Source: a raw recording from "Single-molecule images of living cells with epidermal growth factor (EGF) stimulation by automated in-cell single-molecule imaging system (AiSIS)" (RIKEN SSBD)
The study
In that paper, serum-starved CHO-K1 (Chinese hamster ovary) cells expressing human EGFR-GFP were found, focused and imaged automatically, and a robot added EGF (up to 60 nM) or mock solution.

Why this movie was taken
It is one field from one well (F11, from the file name) in a series of one short movie per well across the inner 60 wells of a 96-well plate; 33 are available here. This well's EGF dose or mock status is unknown, as is the time since any addition; no addition is recorded during the movie. Grey is EGFR-GFP in the basal plasma membrane, by TIRF at 488 nm. A spot may be one receptor, a cluster or unresolved neighbours. Single panel, 512 x 512 pixels, 0.072 µm per pixel (37 µm across); 100 consecutive frames, 33 ms apart, 0 to 3.3 s. Already scaled to 8 bits, so brightness cannot be compared between movies and the brightest spots may be clipped; lightly smoothed, fixed contrast, no time binning or bleaching correction.

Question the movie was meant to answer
How are the EGFR-GFP spots distributed on the basal membrane, and how do their positions, brightness and number behave over 3.3 s?

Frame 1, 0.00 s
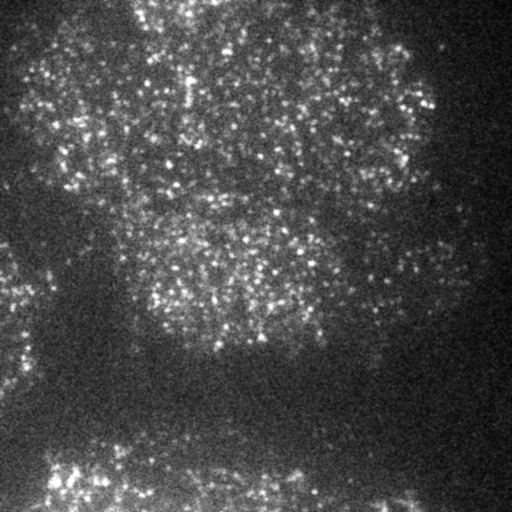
These CHO-K1 cells display human EGFR-GFP, a receptor tyrosine kinase that spans the plasma membrane once, and TIRF picks out the receptors in the membrane pressed against the glass. In other work, unliganded EGFR diffuses laterally as monomers and some preformed dimers. EGF favours active dimers that phosphorylate each other's tails and recruit adaptors such as Grb2, and receptors then tend to cluster, slow down and enter clathrin-coated pits. CHO cells have little or no EGFR of their own, so the tagged receptor should dominate the response. Over 3.3 s the movie can test mobility, clustering and loss of fluorescence, but hardly the slower course of endocytosis.

At the start, a broad, lobed adherent area, possibly more than one cell, carries hundreds of separate receptor spots, with parts of neighbouring cells at the field edges and nearly spot-free gaps between. Receptors are unevenly spread: they crowd in the lower lobe and along several lobe margins, and are sparse and dim in the lobe to its right, perhaps because that membrane sits farther from the glass. A few brighter spots and a short linear streak could be clusters, membrane folds or unresolved neighbours. One frame cannot show mobility, and the pattern does not reveal whether EGF is bound.

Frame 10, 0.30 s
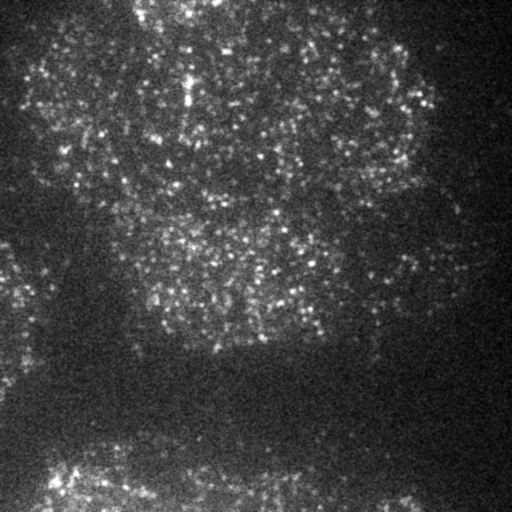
The receptors now separate into two mobility behaviours. Many dimmer EGFR-GFP spots have rearranged or disappeared within 0.3 s, while a subset of brighter ones, such as those in the centre of the upper area and along the upper edge of the crowded lower lobe, stay almost in place. Free EGFR diffusing at the roughly 0.1-0.3 µm²/s reported elsewhere would move about half a micrometre in this time, enough to scramble dim spots this crowded. The steady spots are probably receptors held in clusters, coated pits or cytoskeletal corrals, which can occur with or without EGF.

The lower left margin of the upper area has lost several bright spots and the lower lobe looks slightly dimmer; with the cell outline unchanged, GFP bleaching is likelier than internalisation, with some diffusion. The linear streak stays put but its lower end sharpens into a compact bright spot, suggesting receptors concentrated on a fixed membrane fold or fibre-like structure.

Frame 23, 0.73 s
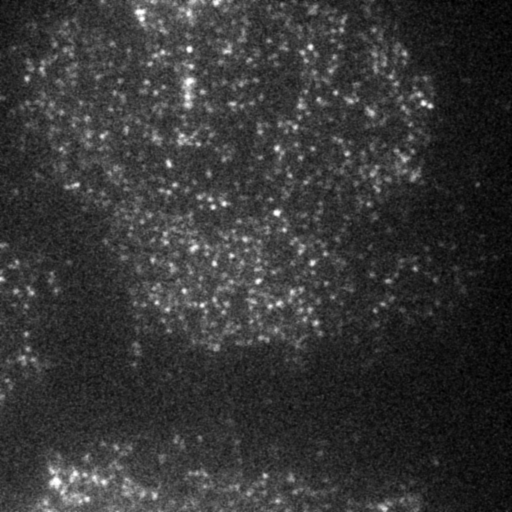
The immobile receptor population holds while the rest keeps exchanging. Bright EGFR-GFP spots in the middle of the upper area, just above the crowded lower lobe and at the upper area's right margin stay in place from 0.30 to 0.73 s, so they are probably confined rather than briefly paused. Most dim spots between them cannot be matched, as expected for freely diffusing receptors at this density.

Confined spots also lose signal in place: one toward the upper area's lower left margin drops to about a third between 0.53 and 0.73 s without moving. With the gradual dimming across the lobes, this fits GFP bleaching of one or a few fluorophores. Uptake of many receptors this fast is unlikely.

The cell edge, by contrast, gains receptors. A faint patch, drawn out into threads at about 0.57 s, shows beyond the lower lobe's lower edge from about 0.43 s. It is probably a thin flap or ruffle extending or settling into the evanescent field.

The compact spot at the streak's lower end has broken into weaker, fluctuating spots, while the streak itself persists, suggesting a fixed structure whose visible receptors change by movement or bleaching.

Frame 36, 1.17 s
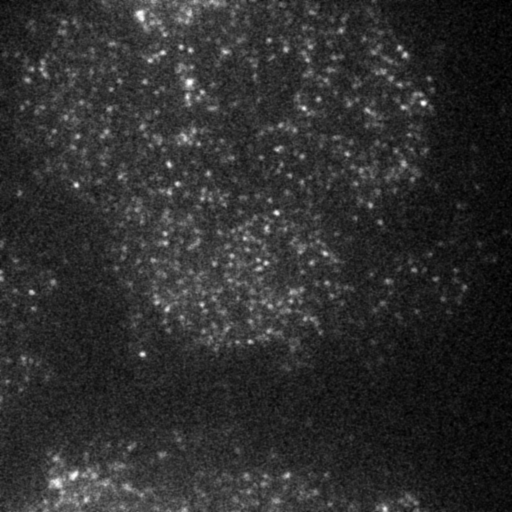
The confined receptors hold their places while much of their surroundings drains of signal. The bright EGFR-GFP spots in the centre of the upper area and just above the lower lobe stay within about 0.1 µm over this 0.44 s, whereas free receptors at the diffusion rates quoted earlier would typically travel about half a micrometre. That strengthens the case for confinement in clusters, pits or corrals; in other cells, immobile EGFR gathers in clathrin-coated pits even without ligand (PMC4648588). The row of spots between these two fades piecemeal, and one of the paired spots at the upper area's right margin fades strongly while its partner keeps its brightness. Gaps between cells dim by about the same fraction as the lobes, so bleaching still fits better than uptake.

The flap at the lower lobe's lower edge brightens against this decline, so the adherent outline is not fixed everywhere.

A bright spot flares at 1.07-1.17 s just outside the lower lobe's left edge, at a place where a spot had already shown at about 0.40 s. Repeated use of one site favours receptors on a thin membrane extension over a vesicle entering the evanescent field; neither exocytosis nor uptake can be read from it.

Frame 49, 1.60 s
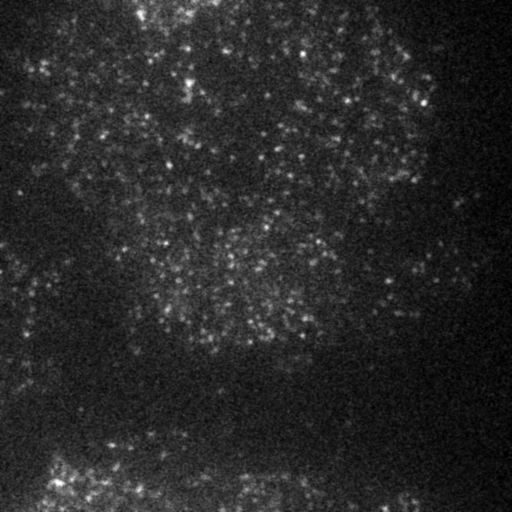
Confined receptors keep their positions but lose signal one by one, while the dim, mobile population goes on exchanging. The steady EGFR-GFP spot just above the lower lobe is bright until about 1.30 s, falls to roughly half by 1.40 s and stays at that level in the same place to 1.60 s. That partial drop without displacement is what bleaching of some of several fluorophores would give, so the spot probably held more than one receptor. The central spot of the upper area and the one at the right margin barely move. At the lower left margin of the upper area, a fixed spot drops to less than half between 1.53 and 1.60 s, by bleaching or partial escape.

A dim zone is opening in the middle of the upper area, which keeps about 40% of its starting signal against nearly 60% in the lower lobe. Stronger illumination at the field centre could bleach it faster; selective receptor loss is not shown.

The bright spot outside the lower lobe's left edge loses most of its signal at 1.20 s but lingers faintly in place to about 1.50 s, as expected for receptors on an extension that partly bleach or leave. The flap at the lower edge broadens until about 1.40 s and stays visible. Nothing here distinguishes EGF from mock.

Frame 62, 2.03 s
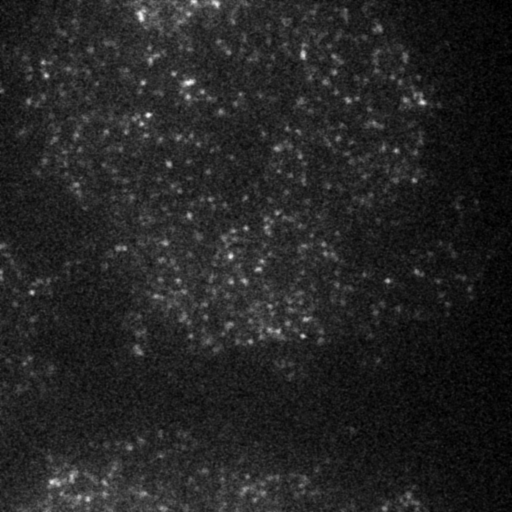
Confined receptor sites can gain signal as well as lose it. The bright EGFR-GFP spot in the centre of the upper area keeps its intensity through 1.80 s, drops by about a third between then and 1.90 s, and stays weaker in the same place to 2.03 s. A sharp partial loss without displacement suggests that some of several fluorophores bleached, so the site probably held more than one receptor.

In the middle of the lower lobe the reverse happens: a modest spot already in place brightens by about 1.73 s and remains bright and fixed. Another receptor may have diffused in and been trapped there, or a dark GFP may have recovered; dimerisation cannot be inferred from brightness alone.

The streak's upper bright spot broadens sideways from about 1.97 s, so receptors are still shifting around that fixed structure. Elsewhere, dim receptors exchange and the lower lobe keeps fading, consistent with bleaching, but its edges stay active. The flap at the lower edge now reaches about 1 µm farther out than at the start, and the extension outside the left edge lights up again at about 1.93 s. A spot in the sparse right lobe also stays put, showing that confinement is not limited to crowded membrane.

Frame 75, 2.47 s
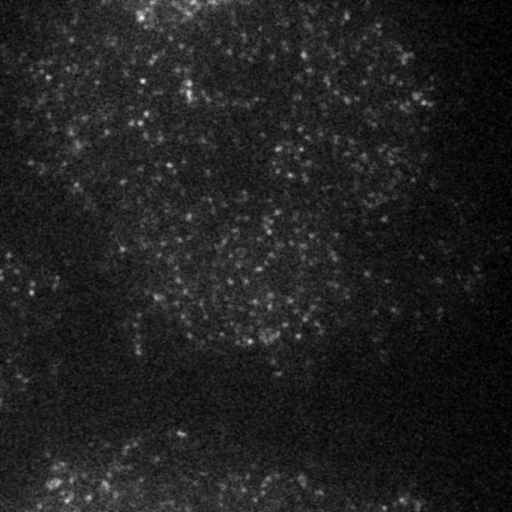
Receptors at confined sites flicker in both directions, although loss still dominates. The EGFR-GFP spot that brightened in the middle of the lower lobe stays bright through 2.10 s, then drops by 2.17 s to well under half, and a weak signal holds in the same place to 2.47 s. So abrupt and partial a loss suggests bleaching of some of several fluorophores, though release of one receptor into the mobile pool cannot be excluded. The fixed spot in the sparse right lobe is still clear at 2.33 s but only faint by 2.47 s.

One site just right of the dim central zone shows the opposite. It nearly goes dark at about 2.07-2.10 s and returns to full brightness in the same place by about 2.23 s. Brief GFP blinking is the simplest reading, with refilling by another receptor possible. At the upper edge of the cell below, a spot appears by 2.27 s and lasts to 2.47 s, by capture or recovery.

At the streak, the sideways broadening has gone and the signal is elongated along its original line again. Outside the lower lobe's left edge, receptors now form a beaded row, best seen at 2.47 s, which supports a thin membrane extension there. The lower lobe itself continues to dim.

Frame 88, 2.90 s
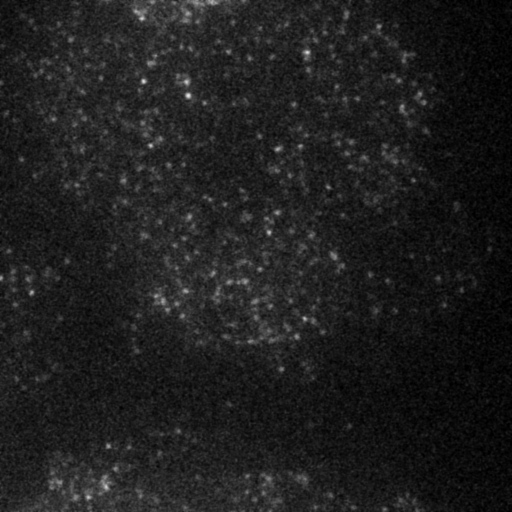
Confined receptor sites go on losing signal in abrupt steps while their positions hold. The central EGFR-GFP spot of the upper area, now at the left border of the dim zone, had held its weaker level since about 1.90 s and drops again between 2.83 and 2.90 s, still without moving. Two downward steps at one fixed site make several fluorophores there more likely, as bleaching one after another would give. The site right of the dim zone that had blinked back also falls to about half by 2.90 s. The weak remnant in the middle of the lower lobe goes dark by about 2.80 s.

At the streak, the signal resolves by 2.67 s into two spots on the original line. The upper one dominates until 2.83 s and the lower one at 2.90 s. Receptors probably occupy separate sites along one fixed structure, with movement, blinking or bleaching shifting the balance.

Lower in the same lobe, neighbouring spots hold their places, now within a short arc that could be chance alignment. Beyond the lobe's lower edge, the flap persists and now carries distinct compact spots, so receptors are visible on membrane that hardly showed at the start. That is a local edge change; EGF need not be its cause.

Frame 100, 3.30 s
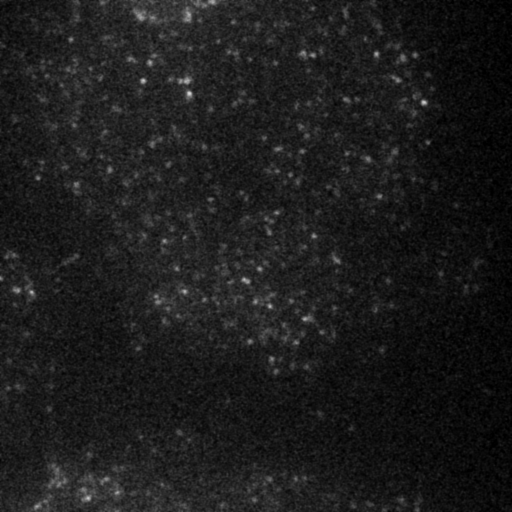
Receptors appear to move along a thin membrane process in the gap between the left-hand neighbour and the main cell. A compact EGFR-GFP spot there, bright at 3.03 s, shifts about 0.6 µm away from the neighbour between 2.90 and 3.23 s, with a faint line trailing toward the neighbour by 3.10 s, and is a short oblique streak at 3.30 s. The process is probably a filopodium or retraction fibre, with receptors diffusing along it, although movement of the process itself or several receptors in a row would look similar.

In the lower lobe, most of the short arc disperses by 2.97 s while one bright spot on it persists, so the arc was probably chance alignment. The row along the lobe's lower edge also breaks up by about 3.10 s. Beyond that edge the flap still holds distinct spots at 3.30 s. At the original fixed streak, sideways broadening recurs by 3.23 s, this time as a row on one side only, so receptors pass beside it repeatedly without a fixed path.

Overall, confined sites outlast the mobile pool's rearrangements, total signal declines mainly as bleaching would predict, thin membrane at the cell edges changes within seconds, and EGF status remains unresolved.

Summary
EGFR crosses the plasma membrane once and diffuses in it. In other work, EGF favours active dimers, clustering, slowing and, over minutes, uptake. At 0.00 s, hundreds of EGFR-GFP spots covered the lobed adherent area, crowded in the lower lobe and sparse in the lobe to its right. By 0.30 s many dim spots had rearranged, as expected for mobile receptors, while brighter ones mostly stayed. One site at the upper area's right margin held its place from 0.00 to 3.30 s. Confined sites lost signal in abrupt, often partial drops without moving; the central site stepped down twice (1.80-1.90 and 2.83-2.90 s), so it probably held several fluorophores. A few brightened or returned (1.73 and 2.23 s), by capture of receptors or recovery of dark GFP. Fluorescence fell to under 40% by 3.30 s, and the spot-free gaps dimmed by about the same fraction, so GFP bleaching explains the decline better than uptake. The main outlines held, but a thin flap beyond the lower lobe's lower edge gained receptor signal from about 0.43 s.

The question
The movie answers it partly. Distribution is clear: receptors form an uneven field of spots, dense in the lower lobe and along several margins (0.00 s), and much sparser by 2.47 and 3.30 s, with a dim zone opening in the middle of the upper area. About 30% of detected spots stay within roughly 0.1 µm through 0.3 s and 13-19% through 1 s, against under 1% by chance; about 60% of the brightest quarter but only 10-20% of the dimmest stay for 0.3 s. Detection favours bright spots, so these are not true immobile fractions. Brightness and visible number fall throughout, mostly as bleaching would predict, although dimming also pushes spots below detection. Diffusion coefficients and receptors per spot need full tracking and step analysis. Nothing here shows whether EGF was present, because confinement, even in coated pits, also occurs without ligand (PMC4648588).

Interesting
1. A fixed streak in the upper area holds receptors from 0.00 to 3.30 s, shrinking from about 2 µm to two spots about 1 µm apart, with sideways spread near 1.97 and 3.23 s. It could be a membrane fold, adhesion or cytoskeletal boundary. Its position is certain, its identity is not. Image EGFR with a membrane dye, actin and paxillin, and perturb actin.

2. Thin membrane at the edges carries receptors and changes within seconds. The flap at the lower lobe's lower edge reaches about 1 µm farther out by 1.9 s and holds distinct spots at 3.30 s. That is fast for ordinary protrusion, so a ruffle settling onto the glass is likelier. Outside the lobe's left edge one site flares at 0.40, 1.07-1.17 and 1.93 s and belongs to a beaded row at 2.47 s, which favours an extension over a vesicle. Such membrane might sample EGF away from the cell body. Confidence is high for the change, moderate for its nature; test with a membrane dye and tracking.

3. Some confined sites gain or regain signal. One beside the dim zone goes dark for about 0.1 s near 2.07-2.10 s and returns in the same place, which looks more like blinking than exchange, though I am not sure. Compare fixed cells, which should still blink, and co-image clathrin with and without EGF.

